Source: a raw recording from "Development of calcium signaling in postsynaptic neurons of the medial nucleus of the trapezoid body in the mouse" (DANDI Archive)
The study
The authors image calcium in neurons of the medial nucleus of the trapezoid body (MNTB), an auditory brainstem relay, in slices from mice aged one day to three weeks, while giving transmitter receptor agonists or trains of electrical stimuli. Hearing begins at about day 12.

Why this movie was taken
It is one of many recordings made to compare calcium signalling across ages and receptors; it was not chosen for what it shows and may be uneventful. The slice is from a postnatal day 2 mouse, sex not recorded. The caption says GABA and glycine were applied; the session name mentions only GABA. Application times and doses are not stored. Widefield GCaMP fluorescence (brighter when calcium rises). Left: fluorescence, fixed contrast, not bleach-corrected. Right: dF/F against each pixel's first 40 s, roughly corrected for bleaching, smoothed, background not subtracted; black -6.3%, dark grey no change, white +18.9%. Motion is not corrected: paired light and dark edges suggest tissue movement, slowly darkening cells may be bleaching, and bands or uniform shifts may be optical. 199 frames, about 3 s apart, 0-595 s; pixels binned 3x3. Scale not recorded; the picture may be rotated or mirrored.

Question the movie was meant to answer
Does calcium in MNTB neurons of this age change when GABA and glycine are applied, and if so in which cells, when and in what direction?

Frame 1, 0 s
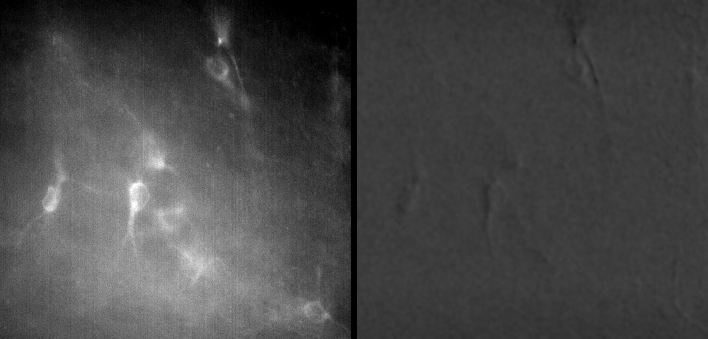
The field holds a sparse set of GCaMP-expressing cells in the newborn MNTB, probably principal neurons. About half a dozen somata can be made out, several as bright rims around a dimmer centre, as expected if the indicator stays in cytoplasm and out of the nucleus, and some extend tapering dendrites or thin processes. The hazy glow around the central group is probably labelled tissue out of focus.

In the mature circuit, each principal neuron is driven by one giant glutamatergic terminal, the calyx of Held, and sends glycinergic inhibition to other auditory nuclei. In rodents that one-to-one contact forms between about postnatal days 2 and 5 [PMC7689866], so these cells are probably still contacted by several smaller inputs. In the neighbouring lateral superior olive, GABA and glycine excite neonatal neurons because internal chloride is high [PMC7547119]; MNTB neurons may be similar. In most immature neurons the importer NKCC1 keeps chloride high, though an exception has been described in the auditory brainstem [PMC4060731]. Opening GABA-A or glycine receptors could then let chloride leave, depolarize the cell and open voltage-gated calcium channels. A calcium rise here would fit that state; no rise could mean the depolarization is too small or shunted.

This frame is part of the baseline, so near-zero dF/F is expected and does not measure absolute calcium. The faint paired light and dark edges fit slight tissue movement rather than signalling.

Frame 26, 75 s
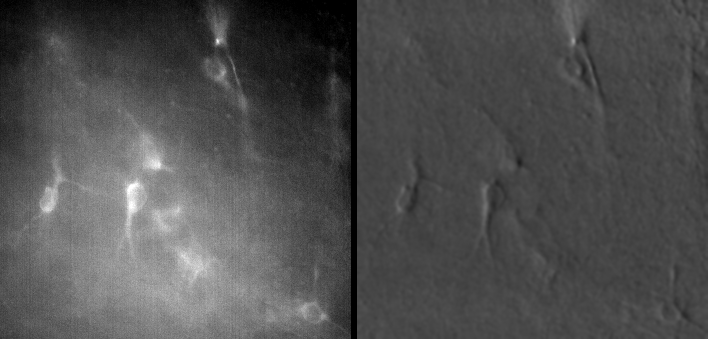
One neuron of the central group, the triangular one, gives the first calcium-like event: its whole body brightens by about a tenth above surrounding tissue at 69 s and fades by 75 s. Entry through voltage-gated channels during a short burst of firing, or a brief synaptic drive, could do this. The cells beside it do not brighten with it, so neither refocusing nor a shared GABA or glycine response explains it well.

The leftmost, lower central and lower-edge neurons stay near their starting level once movement is allowed for. Their paired light and dark edges come from the whole slice sliding steadily in one direction from the start, at first too little to notice.

The fan-shaped process above the uppermost neuron behaves differently. It gains slowly from the first seconds, by about a quarter relative to nearby tissue at 75 s, and the bright spot at its base gains a little too, while the uppermost soma does not brighten. A slow rise in dendritic calcium could do this, but a gradual change of focus is at least as likely because there is no sharp onset. The unrecorded application time leaves open whether any agonist has arrived.

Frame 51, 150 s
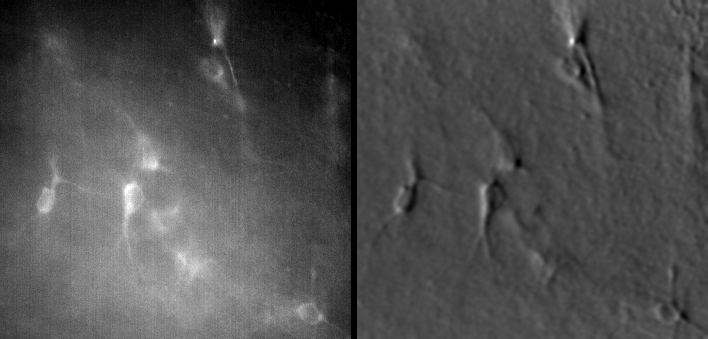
The triangular neuron keeps firing off brief calcium transients while its neighbours stay quiet. Its whole body brightens at about 87, 102, 126 and 138 s, each time for roughly 3-10 s before falling back; the 102 s event is the largest, about 30% above its usual brightness over local tissue, and the others are about 10-15%. Fast, repeated rises filling the soma fit short bursts of action potentials opening voltage-gated calcium channels. They may be spontaneous or synaptic; GABA or glycine could contribute if depolarizing, but nothing in the recording ties them to the drug.

The events come and go far faster than the slice moves, so sliding and refocusing do not explain them. The smooth deepening of light leading and dark trailing edges on all cells, including the tip of this one, is a separate effect of displacement.

No other soma joins in. The fan-shaped process stops brightening by about 117 s and stays paler than at the start, which suits a settled focus change or a slow, maintained rise equally well. From about 141 s the triangular neuron is quiet again, with no transient up to 150 s.

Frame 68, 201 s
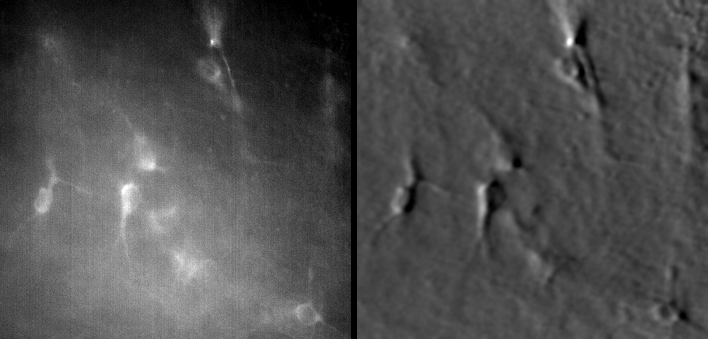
The triangular neuron stays silent between 150 and 201 s, with none of its earlier brief transients. Waning spontaneous drive could stop them; so could GABA or glycine, if opening their channels shunts the membrane and blocks firing even while chloride is high. Without an application time, neither can be chosen.

The other neurons show no calcium response. Somata, processes and the bright spot beside the uppermost neuron all shift together, and the slice now slides about half as fast again as before 120 s, which deepens the paired edges quickly. A change in bath flow might speed such drift, but that is a guess.

The darkening across much of the lower central soma is not a fall in calcium: it lies on the trailing side, and the cell keeps the same brightness over local tissue once its movement is followed. The leftmost soma fades slightly, which bleaching or defocus explains as well as lower calcium. No large rise is shared by these cells.

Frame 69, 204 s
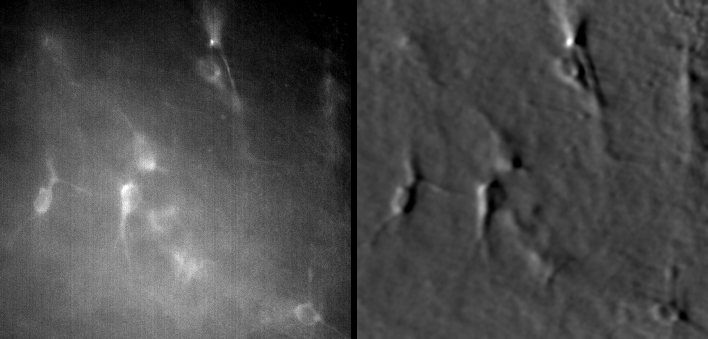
The neurons did not visibly change their calcium between 201 and 204 s. No soma fills with signal, and the leftmost neuron keeps the same bright leading edge and dark trailing edge, as do the central cells and the uppermost neuron with its fan-shaped process. The small differences in the faint tissue between cells look no larger than frame-to-frame noise.

Three seconds is long enough to catch at least the start of a strong GCaMP rise if chloride efflux were depolarizing these cells enough to open voltage-gated calcium channels, so no large shared response begins in this interval. This says little about slow or weak effects: a slight depolarization, or shunting that holds the membrane below the threshold for calcium entry, would look the same, and so would agonist that has not yet arrived.

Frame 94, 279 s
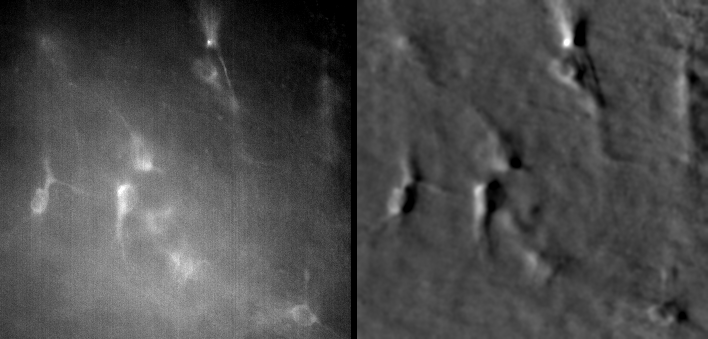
The leftmost neuron gives a small calcium-like event confined to its dendrite. The branch point above the soma brightens from 258 s, peaks at 261 s and fades by about 270 s, while the soma does not change; the thin process leaving the branch may take part weakly. Restricting the rise to one spot points to local calcium entry, for example through synaptic receptors or dendritic calcium channels, or to release from stores. Depolarizing GABA or glycine is possible, but a bath-wide drug would more likely act on the whole cell and its neighbours. At 279 s the same branch begins to brighten again.

The other neurons show no response. The triangular neuron remains silent, and the lower central, uppermost and lower-edge cells keep nearly steady brightness once their movement is followed. The lower-edge neuron's apparent loss of rim comes mainly from its outline leaving its starting place.

By now displacement is a sizeable fraction of a soma's width, so fixed-position dF/F compares cell with former background, and broad dark trailing sides do not report falling calcium.

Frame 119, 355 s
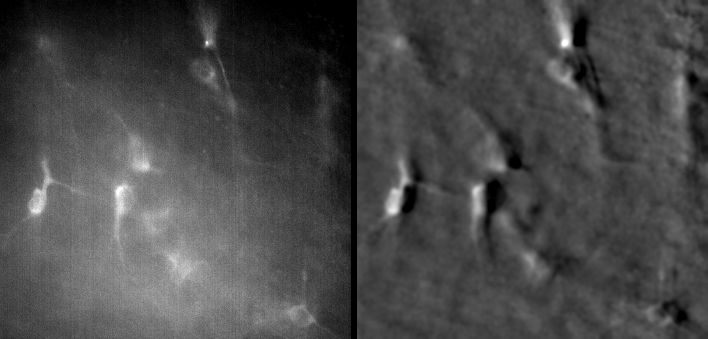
The leftmost neuron undergoes a large, sustained calcium rise. Its dendritic branch point, already brightening at 279 s, is nearly full by 285 s; the soma starts at about 282-285 s, passes half its rise near 290 s and peaks near 313-316 s, roughly doubling in brightness over local tissue. The dendrite leads the soma by several seconds, and the thin processes brighten too, so the signal seems to begin in or near the dendrite and involve the whole cell. By 355 s the soma has lost about a tenth of its gain.

Refocusing or sliding cannot account for this: the slice drifts smoothly, and the lower central, triangular and uppermost somata, followed as they move, change by only about 1%. The dark trailing side is already at the bottom of the display range, so its failure to deepen says nothing.

Chloride efflux through GABA-A or glycine receptors could depolarize the cell and open calcium channels. A rise in one cell alone could equally be spontaneous or synaptic, or a loss of calcium control: in neonatal cortical slices, injured neurons near the surface carry a high calcium load [PMC11232372].

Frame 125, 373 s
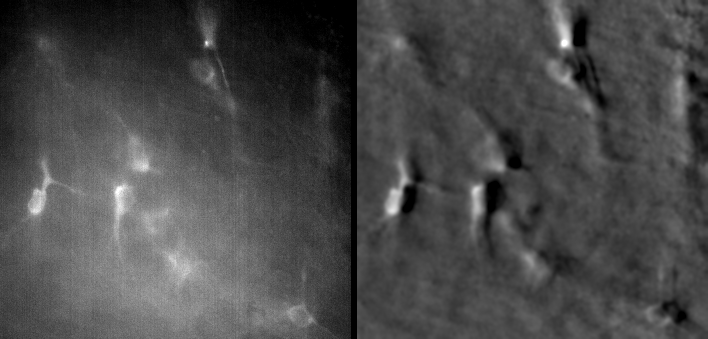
The leftmost neuron's calcium signal is now recovering. From 355 to 373 s its soma loses about a sixth of the gain that remained, and its dendrite dims with it. The decline is spread over many seconds, so it is easy to miss between neighbouring frames.

A single burst of spikes would usually leave a GCaMP signal that fades within seconds. A signal still high a minute after its peak needs either continuing calcium entry, as sustained depolarization could provide, or slow clearance by pumps and mitochondria after a heavy load. The fall now suggests that entry is weakening or clearance is catching up; GABA-A and glycine receptors also desensitize during long exposure, if the drug was the cause.

The lower central, triangular and uppermost neurons keep the same brightness to within about 1%, so bleaching or refocusing common to the tissue does not explain the leftmost cell's fall. No new response begins in any of them.

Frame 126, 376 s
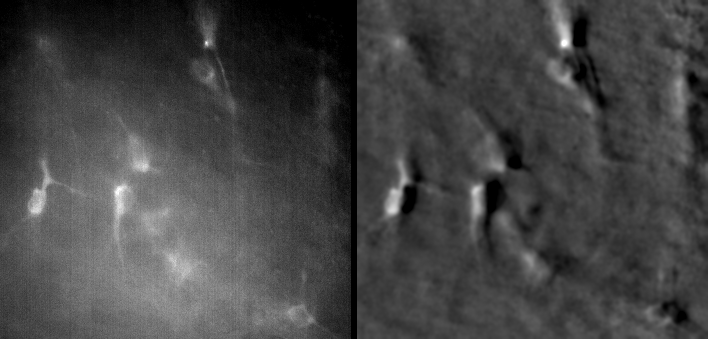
The neurons did not visibly change their calcium between 373 and 376 s beyond a marginal dimming of the leftmost soma. That dimming is within the flicker between frames, so this step alone proves nothing, but it continues the slow decline already under way in that cell. The lower central neuron, the triangular neuron and the uppermost cell keep the same brightness.

A strong GABA- or glycine-driven calcium entry should begin to show within one such interval, so no large shared response starts here. The leftmost cell still holds roughly two thirds of its calcium gain an entire minute after the peak, in line with slow clearance or a depolarization that is only gradually weakening.

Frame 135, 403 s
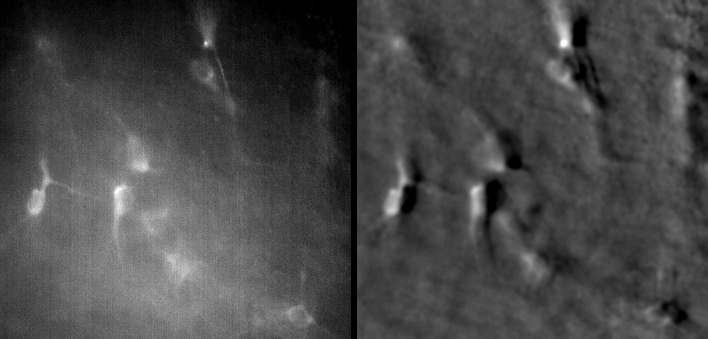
The leftmost neuron continues to lose calcium signal between 376 and 403 s. Its soma drops by about a quarter of what it still had above its pre-rise level, and its dendrite dims as well, so by 403 s little more than half the original gain remains. Pumps and exchangers restoring calcium after entry has slowed would give such a gradual fall.

The other neurons brighten or dim by less than about 2% when followed as they move, which separates this decline from bleaching or a shared change of focus. The slice has slowed from its fastest pace but has not stopped; it creeps at nearly the same rate as in the preceding minute.

No soma starts a new rise. The triangular neuron's slightly broader dark flank fits displacement, and its earlier brief transients have not returned.

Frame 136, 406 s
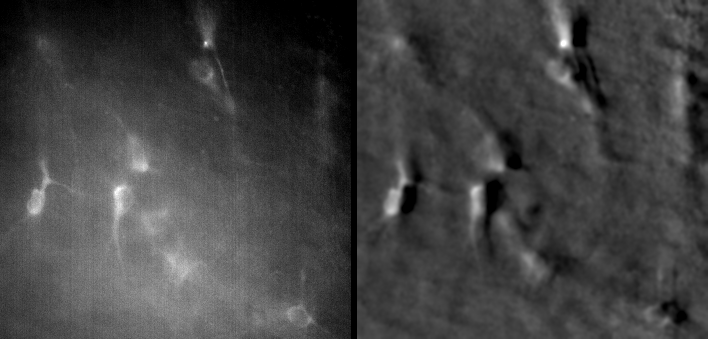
The neurons did not visibly change their calcium between 403 and 406 s. The leftmost soma and its dendrite, the lower central neuron, the triangular neuron and the uppermost cell with its fan-shaped process all keep the same brightness pattern. The tissue between cells dims very slightly, including where no cell body is in focus, so this looks like flicker in light or noise rather than falling calcium in particular neurons.

Three seconds is too short to follow the leftmost cell's slow recovery, which moves by only about one part in a hundred per frame. A strong depolarizing response to GABA or glycine should have begun to fill somata with signal, and none does. A weak depolarization, or shunting that holds cells below the threshold of their calcium channels, would also leave the picture unchanged.

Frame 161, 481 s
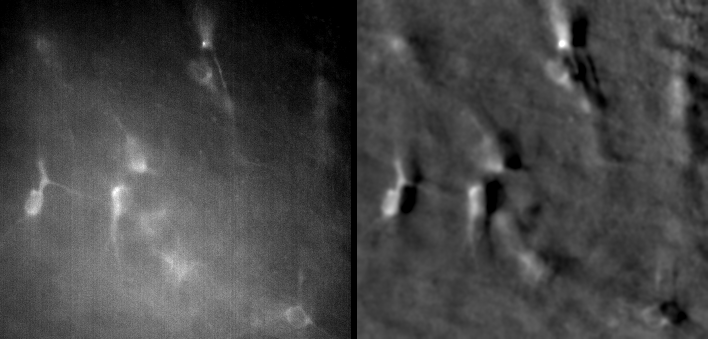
The leftmost neuron's calcium stops falling and turns upward. Its soma reaches a low point near 440 s, still holding a little under half of the gain it made at its peak, then climbs slightly by 481 s. Its dendrite levels off earlier, from about 400 s. Calcium therefore settles on a raised plateau rather than returning to its earlier level, as would happen if some entry persists or clearance is impaired. Lasting depolarization by GABA or glycine could hold it there, and so could injury or internal activity of this one cell.

The remaining neurons show no response: followed as they move, most change by less than 2%, and the lower-edge cell by about 3%. The slice keeps creeping at an almost constant slow rate, and small changes in how crisp their rims look fit slight refocusing.

The recovery followed by a new climb in one cell, with stable neighbours, is hard to produce by drift.

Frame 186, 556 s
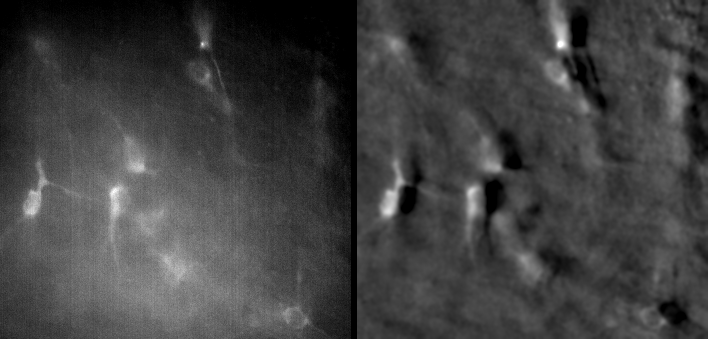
The leftmost neuron makes a second, slower calcium rise. Its soma brightens from about 487 s, reaches a maximum near 525-530 s at roughly four fifths of the first peak's gain, and is slightly lower by 556 s. The dendrite hardly changes this time, though the thin process toward the central group is a little brighter, so the renewed signal is mainly somatic; the first rise had begun in the dendrite. The two episodes may therefore differ in source, for example dendritic entry first and somatic channels or internal stores later, but the movie cannot tell these apart.

The other followed somata change by less than 2% while this happens, so refocusing of the slice is not a good explanation. A drug wave reaching the whole slice should also have involved them, unless they lack the receptors, the chloride gradient or the excitability.

All the cells creep slightly further the same way, and the rims of the uppermost and lower-edge neurons remain visible around dim centres, as expected while GCaMP stays out of the nucleus.

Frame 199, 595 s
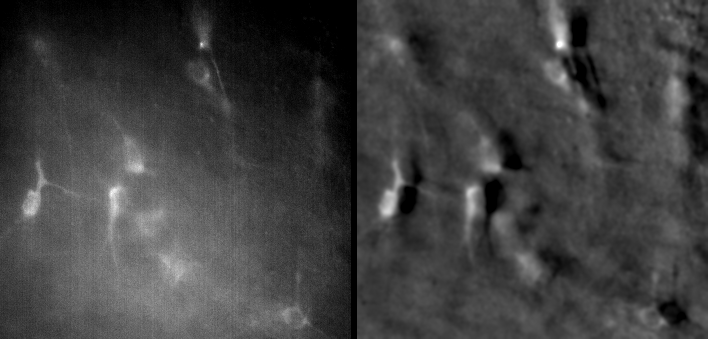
A third neuron joins in at the very end. The out-of-focus cell just beside the lower central neuron brightens at 589 s and is clearly up by 592-595 s, by about a tenth over local tissue and across its whole blurred body, while its neighbours stay level. A quick rise in one cell fits the start of a burst-like or sustained calcium entry; the recording stops before showing which.

The leftmost neuron still holds about 70% of its original gain and declines only slightly after its second rise. The lower central, triangular, uppermost and lower-edge cells show at most a faint fade, which bleaching or slight refocusing explains.

Over the whole movie, calcium rises occur in single neurons at different times, and no rise or fall is shared by the group. High chloride may let GABA or glycine depolarize these cells, but scattered onsets are as well explained by spontaneous activity, synaptic input or slice injury. Without application times, effective agonist delivery cannot be confirmed, and drift can still hide very small responses.

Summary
Three of the newborn MNTB neurons in this field raised their calcium, each alone and at its own time. The triangular neuron of the central group gave brief whole-cell transients at about 69, 87, 102, 126 and 138 s, then fell silent. The leftmost neuron first brightened only at its dendritic branch point, near 261 s; from about 279 s the branch rose again, the soma followed within seconds, and its brightness over local tissue roughly doubled by 313-316 s. It recovered more than half of that gain by about 440 s, rose a second time to about 525-530 s, mainly in the soma, and stayed raised to the end. The out-of-focus neuron beside the lower central cell brightened from 589 s, just before recording stopped. Meanwhile the whole slice slid one way throughout, fastest near 190 s and slower after 290 s, by about a soma's width in all. That sliding produces the paired light and dark edges and had hidden these events in fixed-position dF/F.

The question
The movie answers only partly. Calcium does change, upward, in three cells, but no rise or fall is shared: from 279 to 310 s the leftmost soma doubles while the lower central, triangular and uppermost cells, followed as they move, change by about 1%. Confidence that these rises are real is high, because they are confined to single cells and are too abrupt for the smooth drift; confidence that GABA or glycine caused them is low. In another recording from the same mouse, several somata brightened together from about 150 s, after an abrupt field-wide dimming that may mark an optical disturbance or solution change; no comparable shared event appears here. In a second mouse of the same age, single cells stepped up at scattered times, more like this one. Dark trailing sides, plain at 201 and 595 s, reflect displacement and do not show falling calcium. Without application times, neither a drug effect nor a true lack of response can be established.

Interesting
First, the leftmost neuron's signal began in its dendrite: a local event near 261 s, then a rise that led the soma by several seconds. Local synaptic or channel-mediated entry, or release from stores, could do this. Confidence in the order is high, in the mechanism low; faster imaging with calcium channel, receptor and store blockers would test it.

Second, that neuron stayed raised for five minutes, with partial recovery and a second climb. Lasting depolarization by GABA or glycine could do it if chloride is high, as in neonatal neurons of the lateral superior olive [PMC7547119]. Failing calcium control is an alternative, since injured neurons in neonatal cortical slices carry a high calcium load [PMC11232372]; the partial recovery argues against simple terminal overload. A cell-death dye, washout and receptor blockers would separate these.

Third, the triangular neuron fired its transients only between 69 and 138 s. Before hearing, activity in this pathway arises in the cochlea [PMC7689866], which a slice lacks, so local synapses or the cell itself must drive them. Their end could be chance or shunting by arriving agonist, a guess; a logged application time and a longer record before drug would tell.

